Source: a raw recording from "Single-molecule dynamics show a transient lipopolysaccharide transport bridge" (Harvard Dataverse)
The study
The authors label one subunit at a time (LptA, B, C, D or E) of the machine that carries LPS from the inner to the outer membrane, and film single molecules by TIRF microscopy in bacteria, inferred to be live Escherichia coli. Fast movies serve for tracking and slower ones for spot lifetimes; some other recordings use arabinose induction of LptC variants or LpxC inhibition.

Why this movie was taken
It is one of several untreated LptC recordings for lifetime imaging, not chosen for what it shows. Grey is LptC, the inner-membrane-anchored subunit (tag and exact dye unknown). TIRF lights only the cell side next to the coverslip; cell outlines are not shown. There is no stimulus. The 150 frames are 0.50 s apart, 0 to 74.8 s, the start of a 200 s recording; exposure is unknown. The crop is 30.7 µm wide, 0.080 µm per pixel after 2x enlargement, lightly smoothed, with static background subtracted, fixed contrast and no bleach or drift correction. Spots are diffraction-limited; bleaching, blinking or leaving the lit zone can also end them, and some may be dye on the glass.

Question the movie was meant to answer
How long do individual LptC spots stay visible in one place in untreated cells, and how do they behave meanwhile?

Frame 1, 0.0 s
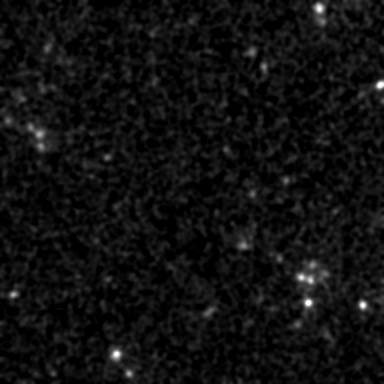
In these bacteria, probably live E. coli, LptC works in the relay that carries newly made LPS across the periplasm to the cell surface. Other work shows that the ABC transporter LptB2FG uses ATP to pull LPS out of the inner membrane. LptC, anchored there by a single helix, receives it through its periplasmic β-jellyroll domain and passes it to LptA, which leads to LptDE in the outer membrane. An LptC molecule outside a complete bridge should diffuse through the fluid inner membrane, whereas one tied through LptA to the slow-moving outer membrane should stay put. Spot lifetime therefore probes how long such a tether holds, up to the limit set by bleaching.

At this moment, without any stimulus, labelled LptC is sparse. Roughly a dozen clear spots stand out, and several of them gather within a patch a few micrometres across, about the size of one cell or a few neighbours. The sharp spots are candidates for LptC held still during the exposure. The fainter, smeared signal around some of them could be LptC diffusing, or molecules deeper in the lit zone. Isolated bright spots could also be dye on the glass. One frame cannot show which spots are bound; that needs their persistence over time.

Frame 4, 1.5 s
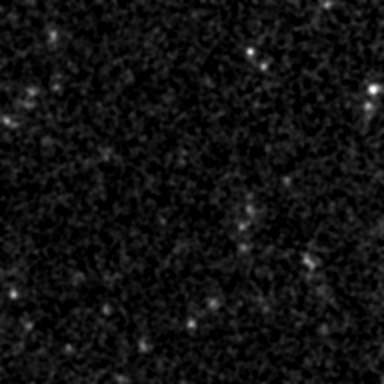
LptC already splits into two behaviours within 1.5 s: some molecules hold their place while others move on, as expected if only part of the pool is tethered at any moment. In the crowded patch, the spots rearrange at every half-second step, so their identities cannot be followed. In other work a bare single-helix protein diffuses in this membrane at about 0.4 µm²/s (PMC4276291), or roughly 0.9 µm per half-second. Shifts of only a few tenths of a micrometre would therefore fit a slower LptC, perhaps one carried by the larger LptB2FG complex but outside a complete bridge.

Just beside that patch, one sharp LptC spot stays essentially in place for at least 1 s and is gone by 1.5 s; an isolated neighbour disappears by 1.0 s. Either could be release followed by diffusion, but a single-step loss is equally compatible with bleaching, and the isolated one may be dye on the glass. A few dimmer spots persist throughout, making them better candidates for bound LptC. Three or four spots also line up over about 4 µm by 1.0 s, possibly marking one rod-shaped cell or two end to end.

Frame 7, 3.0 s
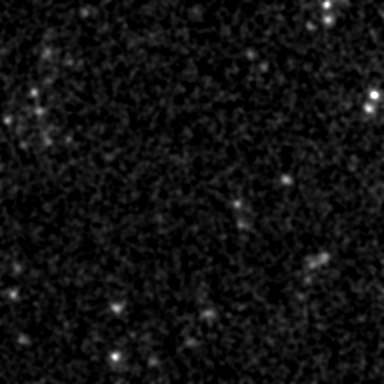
LptC keeps showing two behaviours, and the still fraction is now clearer. Several spots hold their place within about 0.2 µm through all four time points, including a pair about 1.6 µm apart and two isolated spots. Such confinement fits LptC tied through LptA to the outer membrane, though dye on the glass would look the same. Both members of the pair end dimmer. The fainter one has not moved, but the brighter one drops sharply at 3.0 s as it shifts by about 0.2 µm, so movement may contribute as well as blinking.

Elsewhere LptC appears mobile. The file of spots goes from three or so to one, then back to two, all within the same few micrometres. Successive spots lie up to about 1.3 µm apart across the file, more than one cell's width, so it is probably a small group of adjoining cells. Untethered molecules seem to diffuse in and out of focus there, with their identities lost between exposures. Another spot, if one molecule, drifts about 0.8 µm over 1.5 s. A bright spot new at 3.0 s could be LptC being captured or simply pausing; its persistence will tell.

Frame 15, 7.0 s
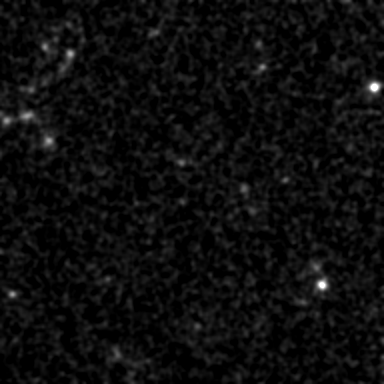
A small still fraction of LptC now outlasts its mobile neighbours. Three dim spots hold their place within about 0.2 µm: one of the earlier pair, an isolated one, and one about 9 µm from the pair. The last dims after 3.0 s but never shifts. Confinement for several seconds is what a tether through LptA would give, though dye on the glass would last too. The pair's other member brightens again at 3.5 s, but about 0.4 µm from where it sat at 2.5 s, and is gone by 4.0 s. Such creep before loss argues against a fixed molecule blinking; release fits better, or a second LptC replacing the first.

At one cell, probably, a bright LptC spot stays put from 3.0 to about 5.0 s. Its close neighbour edges about 0.4 µm along the cell, is missing at 4.5 s, and a bright spot appears about 0.4 µm farther on at 5.0 s, nearly 2 µm from the held one. Later signal shifts by up to about 0.8 µm per half-second within the same 2–3 µm. A transient hold followed by release fits, but so does replacement by another diffusing molecule, since identities are lost between frames. The central file likewise alternates between sharp spots and blur, as expected for untethered LptC diffusing in the inner membrane.

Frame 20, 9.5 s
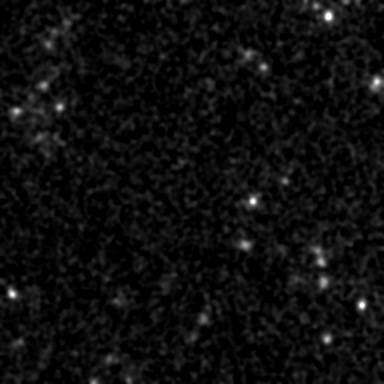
Some LptC molecules now seem to switch from roaming to holding, as expected if a diffusing molecule is caught by a partner. In the central group, a spot at 7.5 s gives way to blur at 8.0 s, then a bright spot forms at 8.5 s about 1.5 µm from the first, probably in the adjoining cell. It is elongated as if still moving or two molecules overlap, then sharpens and settles within about 0.25 µm through 9.5 s. Capture into a bridge fits, but 1 s is only a brief hold. Another spot appears by 8.0 s just beyond the lower-right cells, brightens and stays put for 1.5 s. It sits within 0.1 µm of the isolated spot that went dark by 1.0 s, with no LptC moving around it, so dye blinking on the glass is likelier than capture.

The three long-lived dim spots are still in place at 9.5 s. One nearly vanishes between 7.5 and 8.5 s and returns at the same site, so disappearance alone does not mean release. The signal that shifts near the surviving pair member stays about 1.6 µm from it, so a cell lies close by, but this spot may itself be dye beside that cell. The lower-right spots, which include the earlier crowded patch, keep rearranging over about 2 µm across, too wide for one cell; this is consistent with untethered LptC in several neighbours.

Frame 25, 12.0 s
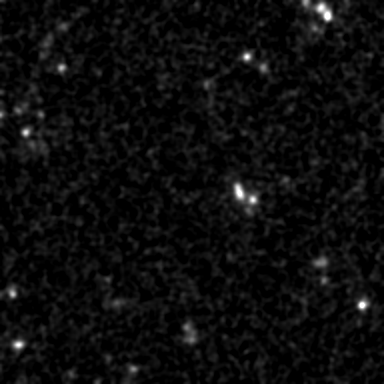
LptC molecules that seemed newly caught now hold for several seconds, which strengthens the case for binding over a brief pause. The central spot that settled at 9.0 s is still within about 0.3 µm of its site at 12.0 s, although it dims and blurs from 11.0 s before sharp signal returns. The brighter spot that appears at 11.5 s lies about 1.8 µm away, on the other side of the group. A second LptC, probably in an adjoining cell, is therefore likelier than release of the first. The bright spot just beyond the lower-right cells has not moved and could still be dye on the glass.

Near the surviving pair member, blurred LptC at 9.5 s sharpens by 10.0 s and stays within about 0.1 µm for 2 s. It lies about 0.5 µm from where the lost partner sat until 2.5 s, so this is a new site rather than the old spot unblinking. Capture of a diffusing LptC fits best, since the blur came first. A bright spot far to the right holds, dims at 11.0 s and is gone by 11.5 s, through release or bleaching.

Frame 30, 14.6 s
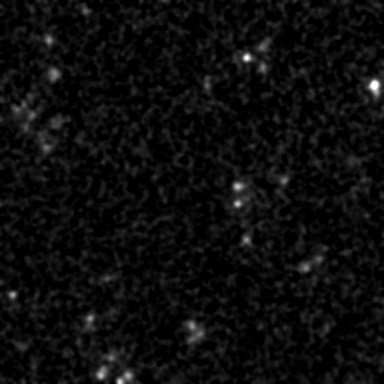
Several LptC holds end within seconds here while a few outlast the whole interval, so the still fraction probably mixes brief and stable holds. The bright spot just beyond the lower-right cells dims at 12.6 s and is gone by 13.1 s, after about 4.5 s at one site. Because that site was already lit and dark once before, blinking or bleaching of dye on the glass is likelier than release. By contrast, the three long-lived dim spots remain near their original sites at almost 15 s, and the new bright site near the dim pair member has stayed occupied for about 4.5 s.

In the central group, an elongated signal at 12.0 s resolves into a spot held within about 0.1 µm from 13.1 s, beside signal that keeps rearranging; a mobile LptC probably passed a tethered one. About 4 µm along, blur at 13.6 s sharpens at 14.1 s and stays within roughly 0.3 µm, a possible new capture. A very bright spot appears abruptly far to the right at 13.6 s and holds for 1 s: capture, unblinking or dye landing on glass.

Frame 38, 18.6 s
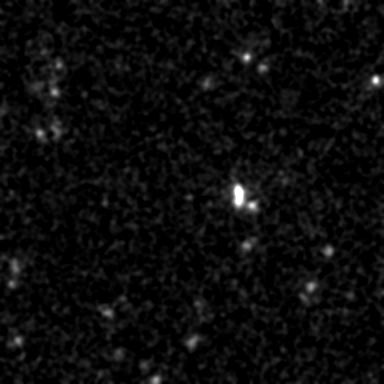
LptC gathers strikingly in the central group by the end, where stationary and moving molecules share a few micrometres of membrane. Two signals about 1.4 µm apart stay within roughly 0.3 µm of their sites from 14.6 to 18.1 s, as tethering would predict. Signal about 1 µm to their side, probably in the adjoining cell, shifts about 0.7 µm between 17.1 and 18.1 s. Another appears between the two by 17.1 s, and by 18.6 s they merge into one very bright streak. Several LptC molecules overlapping would explain this, but so abrupt a jump could include unblinking, so it need not mean bridges clustering. The possible capture about 4 µm along blurs by 16.1 s, so it was brief.

The far-right bright spot holds until 17.1 s, dims sharply at 17.6 s, then gives way to two by 18.1 s, one nearly as bright; two LptC molecules separating is possible, making dye on glass alone less likely. The bright pair site and its dim partner persist, as does the dim site about 9 µm away. The third long-lived dim site empties by 16.1 s after more than 15 s; LptC seen near it at 18.6 s lies about 0.8 µm away, so even steady holds end, by release or bleaching.

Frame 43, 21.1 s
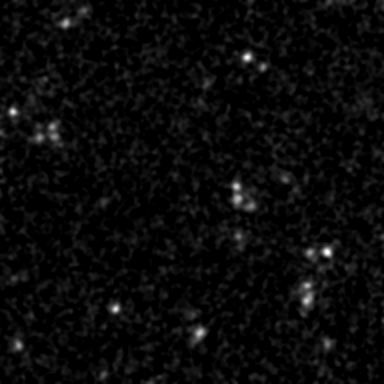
Crowding of LptC in the central group proves short-lived, arguing against a stable cluster of bridges. The bright streak rounds into a compact spot by 19.6 s, shifts no more than about 0.3 µm, then breaks into a dimmer string at 20.6 s and loses about half its signal by 21.1 s. What remains is three dimmer spots about 1 µm apart, the uppermost at the site held since 13.1 s. Overlapping molecules may therefore have passed over a molecule that stayed put, though so abrupt a loss could also be a bright emitter bleaching or blinking above its neighbours.

LptC in the lower-right cells goes from few spots to about six at 19.6 s, spread over neighbouring cells. Two sites stay occupied within about 0.4 µm, one from 19.6 and one from 20.1 s to 21.1 s, while signal beside them comes and goes: possible brief captures amid diffusing LptC. A spot in the large group of cells at the far left likewise holds within about 0.4 µm from 19.6 s. The far-right spot dims and is gone by 19.6 s. The bright pair site, its dim partner and the dim site 9 µm away remain beyond 20 s despite flicker, whereas the fourth long-lived site stays empty, supporting a mix of brief and stable holds.

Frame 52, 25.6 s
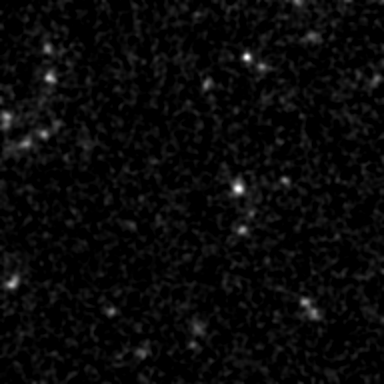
LptC in the lower-right cells drops from several spots to none and then returns within seconds, so its brief holds end while other labelled molecules remain available. Three sharp spots remain at 22.1 s. One brightens, drifts about 0.4 µm and is gone by 24.1 s, when the whole group is almost dark. Two close spots occupy a nearby part of it at 25.6 s. Diffusing LptC probably re-entered the lit membrane or focused signal, although unblinking would look similar.

The central group contrasts with this: the uppermost of its spots stays within about 0.2 µm for the full 4.5 s while its neighbours blur and rearrange. It occupies the site first held at 13.1 s, so that site has stayed filled for about 12.5 s, through the passing crowd. This is long for LptC here and a good candidate for a tether. A sharp brightening there at 24.6 s could be a second LptC arriving or unblinking, so the hold may mix molecules.

The bright pair site, its dim partner and the dim site 9 µm away are still occupied at 25.6 s. The early site that emptied by 16.1 s is not refilled: LptC at 25.6 s lies about 0.8 µm from it. The spot in the far-left group has lost its site by 22.1 s, another brief hold.

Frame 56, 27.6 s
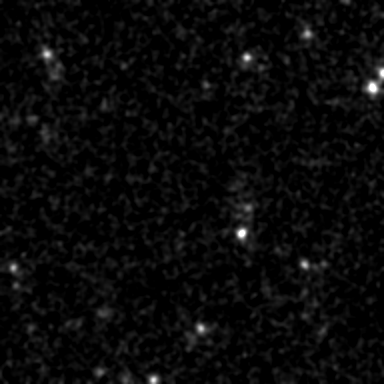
LptC holds hand over in the central group: as one ends, neighbouring sites become sharply occupied. The uppermost molecule, or succession of molecules, held to 25.6 s after about 12.5 s, then fades to blur at 26.1 s. At the same time a spot about 2 µm away, on the side of the adjoining cell and where faint signal already lay, turns bright and stays within about 0.1 µm until 27.1 s before dimming. A second LptC being caught or unblinking there is far likelier than the first molecule jumping. A third site, lower in the group, is occupied within about 0.4 µm from 25.6 s and is the brightest by 27.6 s.

In the lower-right cells, one hold of about 1 s is lost after 26.6 s, while another begins roughly 2.5 µm away. Toward the bottom, a site already sharp at 24.6 s is briefly lost at 25.6 s, then is filled again within about 0.3 µm from 26.1 to 27.6 s, so blinking or a second molecule is as likely as a fresh capture. The far-right pair flares abruptly at 27.6 s, one member at a site dimly occupied at 27.1 s, so unblinking may contribute.

The bright pair site persists and its dim partner flickers. The dim site 9 µm away, filled until 27.1 s, is gone in one step by 27.6 s without shifting, as a bleaching dye would be.

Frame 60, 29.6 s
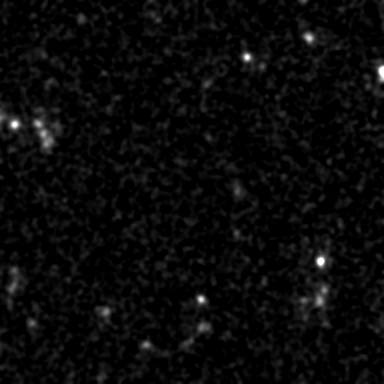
LptC holds end in the central group while they begin in the lower-right one, so tethering comes and goes independently in separate cells, as expected without a stimulus. The central group's bright spot splits into two touching lobes at 28.1 s, shifts about 0.5 µm, then blurs by 29.1 s. Shift before loss makes release or a mobile LptC likelier than bleaching alone.

In the lower-right cells, LptC goes from one clear spot to about five by 29.1 s. Two sites stay occupied within about 0.4 µm for 1–1.5 s. A third, near one edge, is empty at 28.6 s, refills and turns very bright at 29.6 s: capture of another LptC, overlap or unblinking.

Toward the bottom, a spot new at 28.1 s stays within about 0.3 µm, dimming and then brightening, so brightness poorly reports binding. The bright pair site holds within 0.1 µm and has now been filled since about 10 s, nearly 20 s without a gap, though molecules may have exchanged there. The dim site 9 µm away stays dark.

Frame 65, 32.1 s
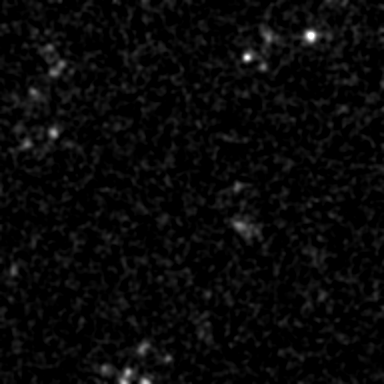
LptC in the lower-right cells goes from crowded to nearly invisible, so fast that separate tethers failing one by one seems unlikely. From 30.1 to 31.1 s at least two neighbouring sites stay occupied within about 0.3 µm, and the bright upper site dims in place. By 31.6 s only two faint streaks remain, and by 32.1 s the group is almost dark, as it was at 24.1 s. Because the pair stays visible, general defocus is unlikely. The gap spans several neighbouring cells, so either they shifted together in the lit zone or their few labelled LptC molecules left or bleached together by chance. Such losses would shorten apparent binding times.

About 5 µm from the pair, a bright spot disappears by 30.6 s and returns at 31.6 s within about 0.2 µm, favouring blinking over release and recapture.

In the central group, LptC sharpens at the upper site at 31.1 s, within about 0.2 µm of the place that emptied at 26.1 s, holds for about a second, then dims. Near the bottom, several spots gather and two stay within about 0.4 µm from 31.1 s. The bright pair site persists past 32 s.

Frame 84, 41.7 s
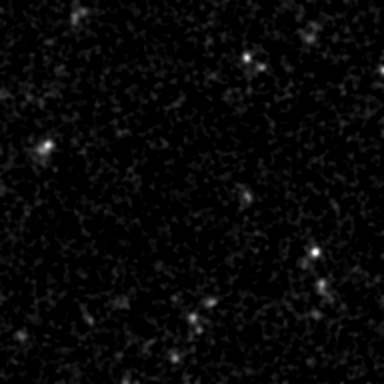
LptC in the lower-right cells returns as abruptly as it vanished, so the dark spells probably reflect chance gaps among a few diffusing, blinking molecules; this weakens the idea that the cells lifted. About four spots appear by 33.6 s, almost none remain at 35.1 s, and three line up by 38.7 s. The brightest of these lies within about 0.2 µm of the brightest at 33.6 s, consistent with blinking or recapture, though coincidence is possible. Another spot, bright at 40.2 s, stays put to 41.7 s.

In the central group, LptC goes from faint blur to two sharp spots about 1.4 µm apart by 38.7 s. The lower site is filled from about 37.7 to 41.2 s and lost by 41.7 s, a hold of only a few seconds. Between this group and the bottom, a site seen at 38.7 s is empty or faint for the next second and filled again from 40.2 to 41.7 s, so it is an interrupted occupancy.

The bright pair site persists past 41 s while the cells dim around it at 35.1 s: stable tethering, successive molecules or dye on glass all remain possible.

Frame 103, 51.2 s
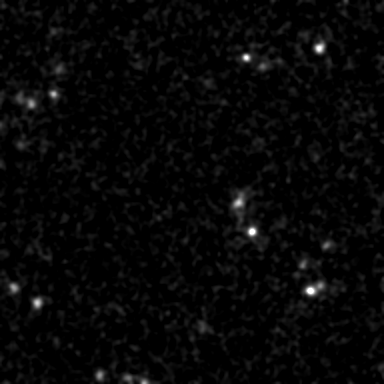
LptC keeps returning to certain stretches of membrane, so an occupied place need not be one molecule's unbroken tether. In the lower-right cells, the bright upper site is held to about 42.2 s, then only flickers to 44.7 s. It is empty at 46.2 s, bright for a single frame at 48.2 s and empty again at 49.7 s. A second site about 1 µm away takes over at 42.7 s, is bright again at 44.7 s, and is empty at 46.2 and 48.2 s. Blinking of a bound molecule, recapture by a nearby partner, or one diffusing LptC replacing another would all fit.

In the central group, blur gives way by 46.2 s to LptC that lingers until 50.2 s but wanders over about 0.6 µm and is missing at 47.7 s. This is looser than a fixed tether, and fits slow diffusion or several molecules. About 3 µm along, a bright LptC spot appears at 48.2 s, holds within about 0.2 µm for 1 s, then shifts about 0.3 µm as it dims and is gone by 50.7 s, so release is likelier than bleaching alone. Another turns bright about 1.4 µm from there at 50.7 s.

The bright pair site stays fixed past 51 s, while other LptC appears about 1.2 µm from it and is gone by 48.2 s. About a dozen clear spots remain, so bleaching has not visibly drained the labelled pool.

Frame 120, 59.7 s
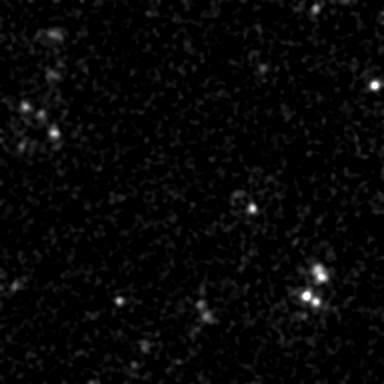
LptC's brightest long-lived site finally empties in this interval, after about 44 s without a gap, so even this steadiest occupancy inside a cell ends within the recording. It is still sharply filled at 54.2 s, half as bright in the next frame, lost by 55.2 s and not refilled except for one frame at 57.8 s, when LptC moving through the cell crosses it. The dim partner, about 1.6 µm away, remains to 59.7 s, but no moving LptC is ever seen around it, so it is probably dye on the glass. An abrupt loss without any shift fits bleaching, fast release or detachment of dye; local defocus does not.

In the central group, a site held within about 0.5 µm from 55.2 s passes through a two-lobed stage at 56.7 s, sharpens at 58.2 s, then empties by 58.8 s. Blur about 3 µm away sharpens there instead, probably another LptC being caught rather than the same one moving.

LptC in the lower-right cells swings from four spots to one, five, one and four again. One spot settles by 57.3 s and stays within about 0.2 µm for 2.4 s, another possible brief capture.

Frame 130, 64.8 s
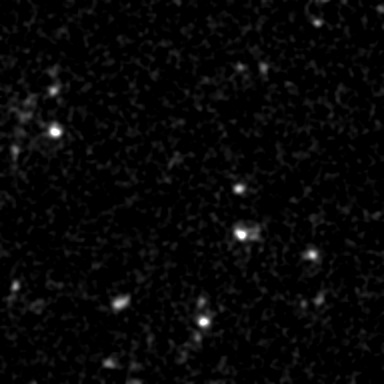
LptC settles at several places in this interval and re-enters some just-emptied ones, so apparent loss need not prove that a tether broke. The clearest hold is between the central group and the bottom, where a bright LptC spot appears at 61.3 s and stays within about 0.2 µm to 64.8 s. Another, in the far-left group, is fixed and bright from 62.8 s. In the central group, the earlier hold stays within about 0.1 µm until 61.2 s and is gone by 62.2 s. Meanwhile blur about 2 µm away sharpens, holds to 62.2 s, fades, and is bright again at 64.8 s within 0.2 µm. A separate cell toward the bottom also regains a spot by 63.3 s after about 2.5 s empty. A blinking tethered molecule, a new LptC caught by the same partner complex, or chance reuse by a diffusing molecule would all do this.

The lower-right cells go from four spots to almost none and back to three by 62.2 s. Two neighbouring sites there then fill and empty separately, which favours individual molecules.

One LptC signal near the far upper right, if a single molecule, moves about 1.2 µm from 62.2 to 64.8 s and dims, unlike a tether. The dim partner site, probably dye on glass, persists past 64 s.

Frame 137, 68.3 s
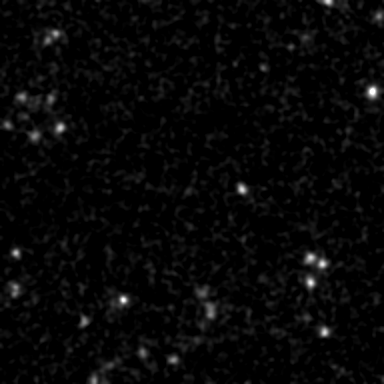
LptC holds end in the central cells while new ones probably form in the lower-right ones. The central group's sharp LptC gives way to a blur that shifts by up to about 0.6 µm, fades and is gone by 68.3 s, favouring untethered diffusion over bleaching in place. Below it, the LptC held since 61.3 s stays within about 0.2 µm and fades at 67.8 s, a hold of about 6.5 s. By 68.3 s only blur remains, centred about 0.9 µm away, either the released molecule or another one.

In the lower-right cells, LptC is nearly dark at 65.3–65.8 s, reappears faintly, then sharpens. One site stays occupied within 0.1 µm from 67.3 s, a streak beside it condenses into a fixed spot, and a dim third brightens nearly in place: possible brief captures, though unblinking would look similar.

Two held spots in separate cells dim together toward 66.3 s, but one recovers at 66.8 s while the other is lost, and other fixed spots do not dim, so a shared focus change is unlikely. The upper central and far-left sites later empty and refill within about 0.3 µm. The dim partner site persists past 68 s.

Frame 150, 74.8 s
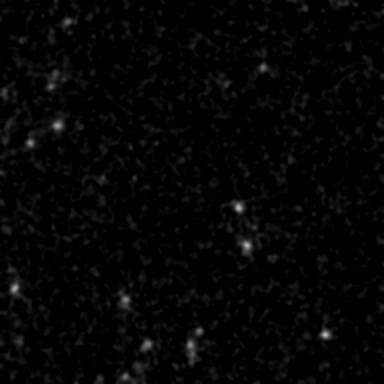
LptC closes this clip as it began, with brief holds turning over while a few sites stay filled. In the lower-right cells, the trio of spots breaks up by 69.3 s. From 70.3 s one site is occupied again, within about 0.4 µm until 73.3 s, and a second for about 1 s; the group is nearly empty by 74.8 s. Just beyond it, a site dark from 69.3 to 72.8 s apart from brief faint signal refills within about 0.3 µm, through blinking, recapture or another molecule.

In the central group, the upper LptC signal shifts about 0.5 µm between 71.3 and 71.8 s, then stays within about 0.3 µm until a further small shift at 74.8 s: a move followed by a loose hold, if it is one molecule. In the large far-left group, LptC stays within 0.1 µm from 72.3 s, a possible capture.

The steadiest LptC now lies in a cell at the far left, fixed within about 0.2 µm through the whole interval and filled since about 59 s, some 16 s in all, as a lasting tether would be. The dim partner site, probably dye on glass, also remains occupied. About a dozen dimmer spots remain, so bleaching or focus may contribute, but labelled LptC is not exhausted. Lifetimes here probably combine tethering, exchange and dye behaviour.

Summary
Other work shows that LptC takes LPS extracted by LptB2FG and hands it to LptA, which leads to LptDE (PMC6744409). LptC held in such a bridge should stay still; free LptC should diffuse in the inner membrane. In another trans-envelope link, coupling did slow an inner-membrane protein to outer-membrane mobility (PMC5852019). No stimulus was given, and both behaviours appear throughout. The trails left by spots show that the central and lower-right clusters are groups of adjoining cells, each about 1 µm wide. In the central group one site stays filled from 13.1 to 25.6 s, while LptC crowds over it as a bright streak at 18.6 s and disperses by 21.1 s. The lower-right cells fill and nearly empty repeatedly, including at 24.1, 32.1 and 65.3 s. The bright pair site, on the line of a cell, is held from about 10 to 54.2 s and lost by 55.2 s. Its dim partner is still present at 74.8 s, but lies off any cell trail.

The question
The movie answers this partly. Most LptC spots keep one place only briefly. Holds of about 1 s are hardly commoner than when the frames are put in random order (about 290 against 250), so many are different molecules crossing one place. Holds of 3.5 s or more are real: about 33 against 6. The longest inside cells are about 44 s (bright pair site), 16 s at each of two far-left sites (0–15.6 s and about 59 to 74.8 s, end not seen), 12.5 s (central) and 6.5 s (61.3–67.8 s). Meanwhile held spots stay within about 0.1–0.4 µm but dim and brighten. Three other lasting spots, the dim partner, the one 9 µm away (gone at 27.6 s) and the one just beyond the lower-right cells (8.0–12.6 s), have no moving LptC around them and are probably dye on the glass. These are site occupancies, not bridge lifetimes. In an untreated companion recording with 1.26 s between frames, still spots lasted about as many frames as here, hence longer in seconds. This hints that light exposure or frame-by-frame linking, not release, ends many of them. Shift before loss, as at 28.1–29.1 s, suggests release or exchange. Bound fraction and mean lifetime need fast tracking and bleaching controls.

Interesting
First, sites refill, but not always for a biological reason. The spot just beyond the lower-right cells is filled at 0.0 s, empty by 1.0 s and filled again by 8.0 s within 0.1 µm, most likely dye blinking on glass. Inside cells, returns within 0.2 µm and 10 s are only slightly commoner than reuse of the same places at unrelated times (26 against about 21), so recapture by an LptDE partner is possible but unproven. Labelling LptD or LptE in a second colour, with fixed-cell and dye-only controls, would separate these.

Second, some LptC signals move steadily but slowly: about 1.2 µm at 62.2–64.8 s. A bare single helix would be expected to spread about 0.9 µm in each half-second (PMC4276291), so this could be LptC in an LptB2FG complex without a bridge. Confidence is low, as molecules may have exchanged. Faster two-colour tracking with LptB, and LptA depletion, would test this.

Third, the lower-right cells' near-empty spells probably reflect chance. Frames without a clear spot are no commoner than random counts predict (12 against about 20), and the counts there do not vary with those in other groups, so nothing requires a shared loss. Confidence is moderate; imaging a membrane marker would confirm that the cells do not shift in the lit zone.

